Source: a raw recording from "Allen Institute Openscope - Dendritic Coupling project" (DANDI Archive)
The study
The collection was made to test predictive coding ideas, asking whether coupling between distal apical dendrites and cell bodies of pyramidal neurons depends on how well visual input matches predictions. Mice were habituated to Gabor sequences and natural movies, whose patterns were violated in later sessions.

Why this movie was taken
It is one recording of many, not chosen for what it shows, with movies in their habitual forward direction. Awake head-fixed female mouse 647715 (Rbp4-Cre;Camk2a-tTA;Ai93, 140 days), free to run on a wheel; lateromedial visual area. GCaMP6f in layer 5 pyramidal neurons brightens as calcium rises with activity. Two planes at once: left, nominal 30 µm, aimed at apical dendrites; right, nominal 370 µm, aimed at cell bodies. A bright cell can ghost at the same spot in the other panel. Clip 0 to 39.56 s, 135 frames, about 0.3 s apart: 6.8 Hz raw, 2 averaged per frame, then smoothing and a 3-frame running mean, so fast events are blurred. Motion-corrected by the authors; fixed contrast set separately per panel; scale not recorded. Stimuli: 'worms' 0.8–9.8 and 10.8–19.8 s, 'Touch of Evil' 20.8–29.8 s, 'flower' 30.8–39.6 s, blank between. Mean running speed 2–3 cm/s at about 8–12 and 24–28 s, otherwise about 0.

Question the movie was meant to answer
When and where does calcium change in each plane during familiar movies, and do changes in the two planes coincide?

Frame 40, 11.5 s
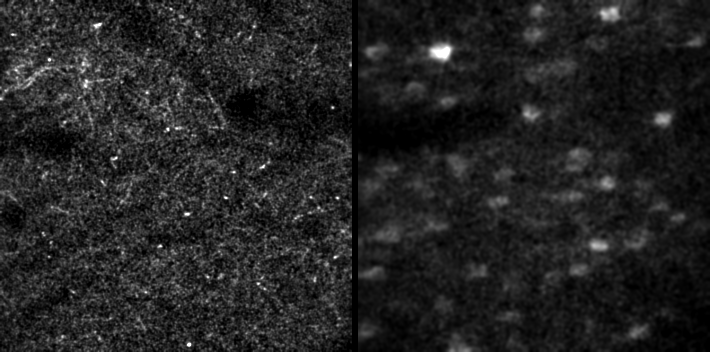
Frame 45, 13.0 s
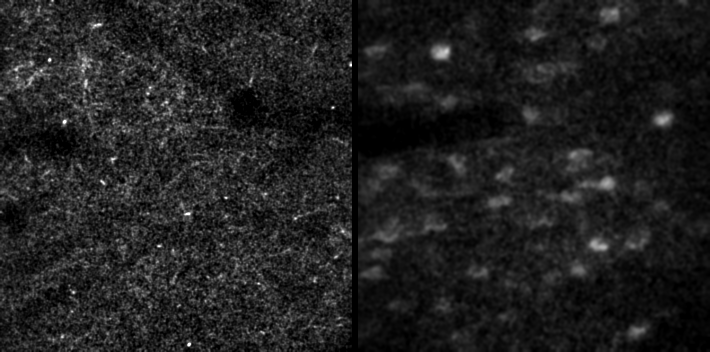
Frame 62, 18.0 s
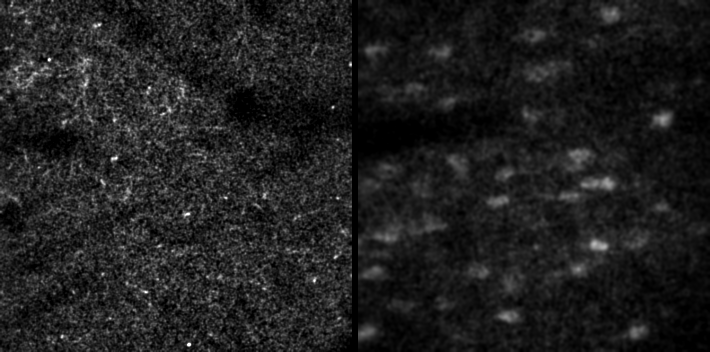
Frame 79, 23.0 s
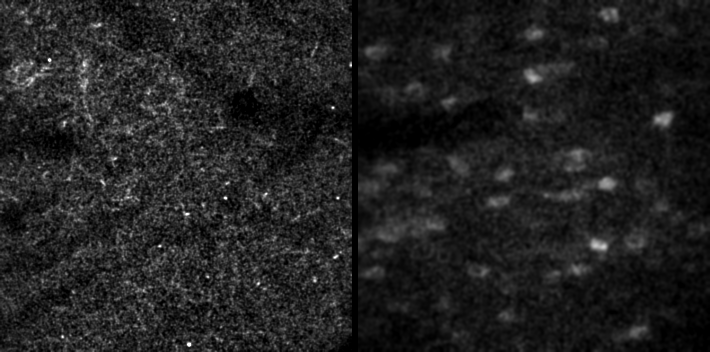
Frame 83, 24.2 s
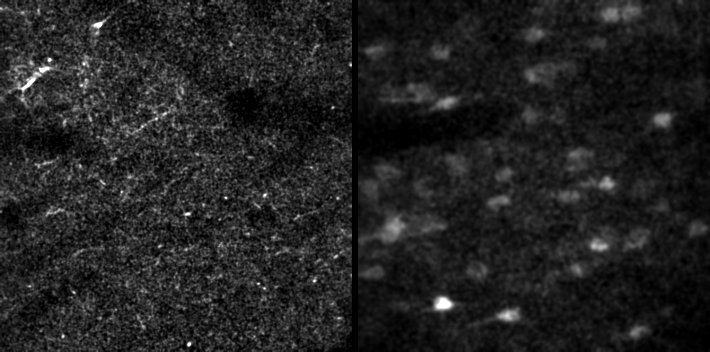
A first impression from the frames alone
The same processes and two somata are active at the same moment of 'worms' in both showings. Seen: the beads, several short segments, the lower-edge soma and the burster's small neighbour brighten about 6-7 s into each showing, 10 s apart. The first time was just before running and the second was with the mouse still, so a shared running state is an unlikely cause. Inference: movie content drives a sparse set of elements in both planes. The forked branch at 7.4 s does not return, so only part of the pattern is reliable. Two showings are few.

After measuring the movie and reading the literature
Same neurons fire at same movie moment
In one mouse, 3 of 69 deep visual-cortex cells lit up at the same moment of a familiar 9-second film clip in all three showings examined, the last one eight days later, while a thin branching fibre near the brain surface did so in the two same-day showings only.

The tests this claim most needs, many repeats with pupil and eye position and the same tuft branches on another day, cannot be run here. What can be run supports the somata and leaves the superficial process open.

Seen: about 6-7 s into both showings of 'worms', a beaded superficial process, small dots, the lower-edge soma and the small cell beside the burster brighten. Frames are still and the planes do not mirror each other. The pattern is partial: 3 of 6 deep units active in the first showing return in the second, as do 3 of 6 tuft sites; the fork, two other segments and the burster do not.

The strongest test used the same mouse and field eight days later, deep planes aligned at r=0.87. Three of 69 units, the small cell, lower soma and corner soma, were active at this moment in all three showings (shift p=0.014). Across the 69 units, 10 of 10 same-movie pairs correlate better than all 26 different-movie pairs, and the true movie labels rank first of 240. This survives removal of the named cells. It is therefore a sparse property of this field. The within-session lag is 10.0 s, which neither averaging nor denoising could produce. Running is not the sole cause, because the second showing was still, but the day-8 showing included running. I infer that movie content times these somata; the visual feature and any role of eye movements are untested. In other mice the deep-plane result is positive in 621602 and absent in 662470, so I claim it for this mouse's field only.

Against a special moment: other windows of 'worms' hold as many reliable units, and lower soma fires more in 'Touch of Evil'.

The superficial part is weaker. The returning beads and dots share a time course, so count as one or few arbors. Given one event per showing, chance gives such a match 14% of the time; the best bead lag is 9.6 s rather than 10.0; and tuft planes of the two days do not register. The arbor is silent at lower soma's largest events and fires at 22 s without it, so it is probably not that cell's tuft, and its beaded spread could be an axon. Coincidence of planes here is not evidence of soma-tuft coupling.

Movie-timed sparse episodes stable over weeks are known in V1 layer 2/3 (PMC8397750), and V1 layer 5 was sampled in PMC8397766. No paper for this dandiset was found. What remains new is a small LM layer 5 case.

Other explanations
1. Running/arousal as sole cause: under 5% for the somata, about 10-15% for the arbor. Showing 2 had 0 cm/s and showing 1 rose before running (metadata); lower soma responds in 'Touch of Evil' with running (main) and without (day 8). But day-8 'worms' includes running, and pupil is unavailable. Movie-locked eye movements not excluded.
2. Chance: about 2% for the deep cells. For the arbor about 20-25%: given one event per showing, a match within 0.65 s happens 13.9% of the time; with three random events in the clip, 4.9%; chosen post hoc.
3. Motion, splicing, crosstalk, processing: under 2%. Averaging and the 3-frame mean blur about 1 s and cannot create a 10 s lag; fixed contrast clips peaks; the day-8 movie was denoised by the authors and the main one was not, yet they agree.
4. Beads are the tuft of an imaged active soma: about 10%. At lower soma's peaks (24.2, 25.7 s) bead z is 0.4 and 0.8; at the bead event (22 s) lower, small and corner cells are at or below 0.1. Rise order flips by about one frame. For it: r=0.58 with the small cell.
5. Beads are an axon arbor: open, about 40%; beaded and spread from (9,7) to (346,171), scale and morphology unrecorded.

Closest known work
Nearest: PMC8397750 (opened). V1 L2/3 GCaMP6s, 30 trials per weekly session: sparse episodes precise in movie time across weeks, unstable gain. Same: sparse timed episodes, stable timing, changing amplitude. Left as new here: layer 5 of LM, two simultaneous planes, 3 of 69 units in one mouse, and one superficial arbor with same-day repeats only.
PMC8397766 (opened): Touch of Evil in V1, weeks, prism subset with 121 L5 neurons; stresses drift; leaves higher visual areas to future work.
PMC9731438 (opened): Allen data, V1 somata, Natural Movie One over three sessions, drift.
PMC8967903 (opened): Allen data with Rbp4 L5 and VISl; reliability vs running, computed on gratings.
PMC6974354 (opened): V1 L5 soma-tuft coupling high; passages read do not test timed movie repeats.
PMC10860604, PMC10192216 (opened): see source section. PMC7018721 (abstract only): sparse reliable V1 responses to natural images.

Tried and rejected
Lower soma as 'worms'-selective: rejected, larger in 'Touch of Evil' in the main clip (17.8 vs 11.5), again active there on day 8.
The 6-7 s moment as special: rejected, 3-4 units pass in many late windows and 4 at 2.6-2.9 s.
An earlier count of '4 sites' in all three showings with p=0.008: corrected to 3 units, p=0.014, since lower soma was counted twice.
(65,95) as a reliable cell: not upheld by detected-unit analysis (nearby unit (60,102) gives 0.6 in showing 1).
Beads on day 8: tuft registration r=0.28, best z 2.1 and 4.2, not testable.
Tuft population reliability: same vs different means 0.11/-0.03 (main), 0.05/-0.07 (day 8), 0.08/-0.11 (621602), -0.03/-0.06 (662470); pairs overlap (day 8 includes a same pair of -0.06) and without the repeaters the main pair is 0.05, equal to a different-movie pair. Hypergeometric p=0.003 discounted because the three sites move together.
Gabor session as negative control: weak, three of four cells hardly signal there and the small cell's trace is flat.
Burster: 2.7 s into showing 1 only; not showing 2 or day 8.

